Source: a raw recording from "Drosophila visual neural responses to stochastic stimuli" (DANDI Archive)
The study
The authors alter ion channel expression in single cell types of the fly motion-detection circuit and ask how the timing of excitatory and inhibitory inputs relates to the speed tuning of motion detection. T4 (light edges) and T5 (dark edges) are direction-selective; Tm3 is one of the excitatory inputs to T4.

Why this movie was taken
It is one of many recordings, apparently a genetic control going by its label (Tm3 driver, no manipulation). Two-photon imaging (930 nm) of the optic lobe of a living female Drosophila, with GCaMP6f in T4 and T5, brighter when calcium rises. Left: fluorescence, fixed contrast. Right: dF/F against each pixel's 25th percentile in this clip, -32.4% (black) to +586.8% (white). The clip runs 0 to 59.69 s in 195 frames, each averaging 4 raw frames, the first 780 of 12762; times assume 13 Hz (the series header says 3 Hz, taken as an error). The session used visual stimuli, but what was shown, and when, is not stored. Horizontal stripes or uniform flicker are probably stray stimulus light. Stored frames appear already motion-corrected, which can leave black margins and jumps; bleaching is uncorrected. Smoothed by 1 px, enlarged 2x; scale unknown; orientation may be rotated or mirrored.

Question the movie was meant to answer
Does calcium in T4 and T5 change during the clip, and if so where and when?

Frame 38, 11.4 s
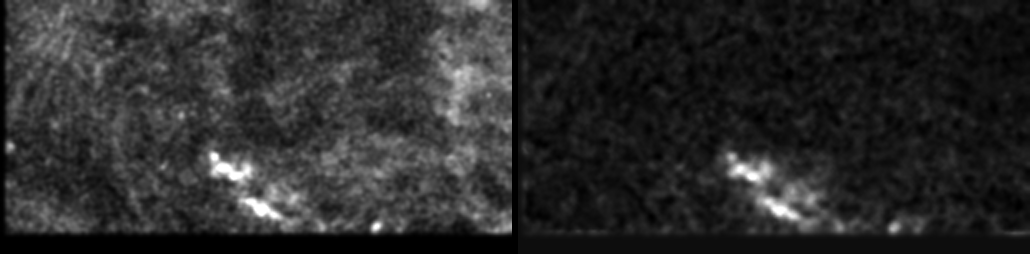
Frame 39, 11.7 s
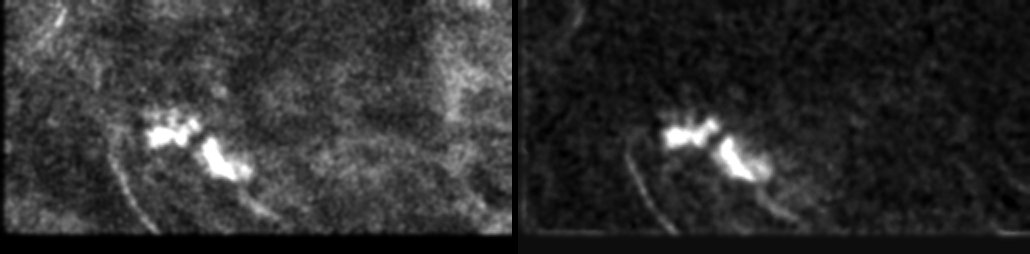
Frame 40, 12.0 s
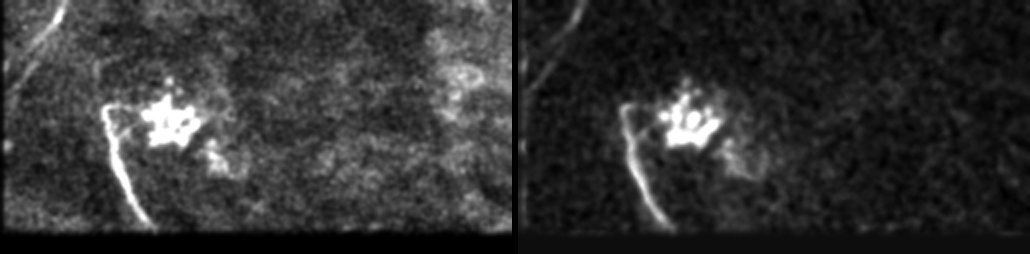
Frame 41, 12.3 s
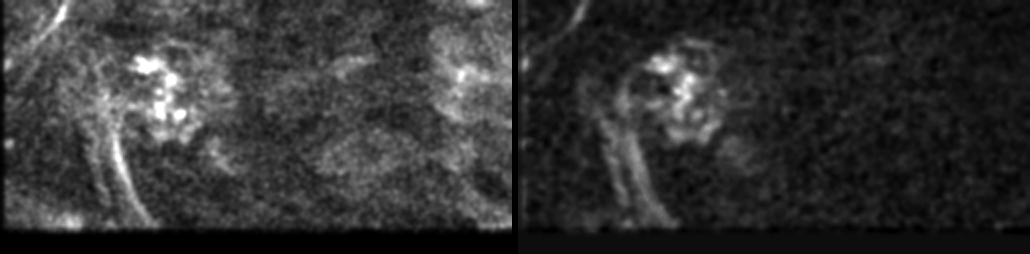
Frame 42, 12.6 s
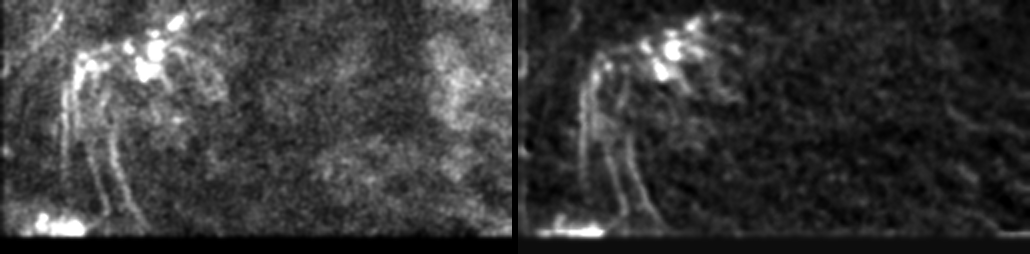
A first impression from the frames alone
Stray light and sweep times together give one self-consistent edge crossing, with opposite directions meeting the same cells at mirrored delays. From my notes, the background starts to change near 8.6, 20.5, 32.5, 44 and 56.5 s, roughly every 12 s. The sweeps lag it unequally. Those running toward the upper edge start about 2.5 s (first), 2.6 s (second) and 2.6 s (fifth) later. The reversed ones start about 0.7 s (third) and 1.2 s (fourth) later. If one edge takes time T to cross the screen, a site reached at t in one direction should be reached at T minus t in the other, plus twice the neural and indicator lag. For the light edges, the two delays sum to about 5.6 s at the upper edge and 5.4 s at the lower margin. The background ramps last about 5 to 5.5 s, so the two agree. The irregular onset gaps (12, 10, 12, 14 s) then need no change in the cells, only receptive fields placed off-centre on the path. The same sum is about 6 s for the probable dark edges, so any extra could hint at a slower OFF response. That last step is speculative, because one stored frame is 0.31 s and ramp onsets were judged by eye. The method would recover stimulus timing and response lag although no stimulus log is stored.

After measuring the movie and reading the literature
Opposite edge sweeps reach sites at mirrored times
In two of six flies, places in the motion-sensing tissue that responded late to one bright-light sweep responded early to a later one, with the two delays adding to roughly 6.1-6.3 s, as expected if an edge crossed a map of visual space and then crossed back.

The decisive tests that could not be run come first: raw 13 Hz timing and a comparison with the stimulus script. What follows rests on one minute of four-frame averages per fly. The clean effect is in two of six movies, both from Tm3 controls; a third Tm3 control (other2) does not show it.

T4 and T5 cells report the direction of moving edges, and their terminals map visual space. If an edge crosses that map and crosses back, a site reached late on one pass should be reached early on the other. The first reader proposed that stray screen light and response times together obey this rule.

The clock is real. The background steps every 12.08±0.12 s in the main movie, in an order shared by all six. The step is nearly equal in dim and bright pixels there, as added light should be and fluorescence should not. The first sweep returns after 48.07 s.

The mirror is good but not exact. In the main movie 196 of 203 blocks have delay sums within 0.8 s of the median, 6.12 s, against at most 71% after shuffling; r is -0.71 over all blocks. The largest region has opposite timing gradients, while one small region runs the wrong way. In other3, 280 of 282 blocks agree and r is -0.95, but the slope, -0.86, differs from -1 and the sum drifts by 0.2 s. The main all-block slope, -0.79, also narrowly excludes -1. My earlier inlier statistics were inflated by the cut itself. The mirror is not shown in the other four movies, clearly absent by this measure in other2 and other5.

Two claims fail. The sites are largely not the same cells: 68% of responsive pixels favour one direction strongly, in neighbouring bands. And no slower dark response is seen here: 0.02 and 0.10 s, below the uncertainty of the clock. Larger values in other movies are unexplained.

The lag is not recovered. Changing the timing rule shifts the sum from 5.90 to 6.69 s, so agreement with a 5.79±0.62 s ramp is loose.

Averaging could blur timing but not reverse it, and clipping does not explain it. A single plane cannot separate layers fully, yet bands timed separately still mirror in 12 of 14 rows. Cause is inferred: an edge probe crossing a retinotopic map.

The source paper could not be opened. The nearest opened work, PMC8769539, already maps T4/T5 fields from edge timing with one delay correction. What remains is practical: stray light can restore a lost timetable.

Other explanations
1. Slower OFF pathway. For: 0.22 and 0.38 s in other3, 0.63 and 0.27 in other6, 0.83 and 0.69 in other2. Against: 0.02 and 0.10 s in main, within clock error. In the other two, cycles of 48.4-48.9 s account for 0.1-0.2 s of this. Not supported here; open elsewhere, about 0.15.
2. Intrinsic wave that happens to reverse. Against: shared timetable in six animals, 48 s repeat. About 0.01.
3. Optical spill between layers. Real in overlap pixels, but does not make the mirror: band-1-dominant, balanced and band-2-dominant pixels sum to 6.11, 6.08 and 6.17 s, and bands timed separately agree in 12 of 14 rows.
4. Display processing. Clipping: unclipped pixels give slope -0.95 (after an inlier cut) and sum 6.11 s; no repeated frames. Averaging of four frames blurs times by 0.31 s but cannot make a 1.9 s range run opposite ways. Excerpting limits sweep 1 to about one and a half presentations and the rest to one. About 0.02.
5. Background is fluorescence. Against in main, other2 and other3: steps hardly depend on baseline. In other4 and other5 the step is smaller in bright pixels, opposite to fluorescence. About 0.03 as main source; calcium still leaks into single ramps.
6. Inlier selection. Explains much of the inlier r and all of it in other6; does not explain main or other3 without the cut.

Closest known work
Nearest, PMC8769539 (opened in passages): GCaMP6f in T4/T5 terminals, ON and OFF edges at 20 deg/s in up to eight directions, receptive-field centres by back-projection after a 9.6 degree delay correction for both T4 and T5 (about 0.5 s at that speed, my arithmetic). Same: edge timing turned into retinotopic position, one shift for both cell types. Differs: known stimulus, single cells, delay from static against moving stimuli, no stray-light clock. Left as new: only recovering the timetable from stray light without a log.
PMC5047565 (opened in passages): terminals form adjacent layers for cardinal directions; gratings, no timing map.
PMC8371135 (opened in passages): receptive fields of T5 inputs from flashed bars; no opposite-sweep timing in the passages read.
PMC8658541 (not opened, abstract only): receptive fields by tomography with drifting patterns.
Cancelling lag with opposite sweeps is recalled as a known retinotopic-mapping method; a check did not find it.

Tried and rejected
Free single-ramp fits, contaminated by neural light. The joint fit failed for other6 (start 2.5 s, ramp 17 s). Inlier r and slope as evidence: rejected after the shuffle control. Absolute sums across flies: starts differ, and cycles read 48.0-48.4 s in three movies but 48.9-49.1 s in three, perhaps a frame-rate difference (untested). Dark sum in other5 (14 s) is not a crossing. The saturation line in a check used the wrong threshold and a check stopped on an error; a check replaces both.

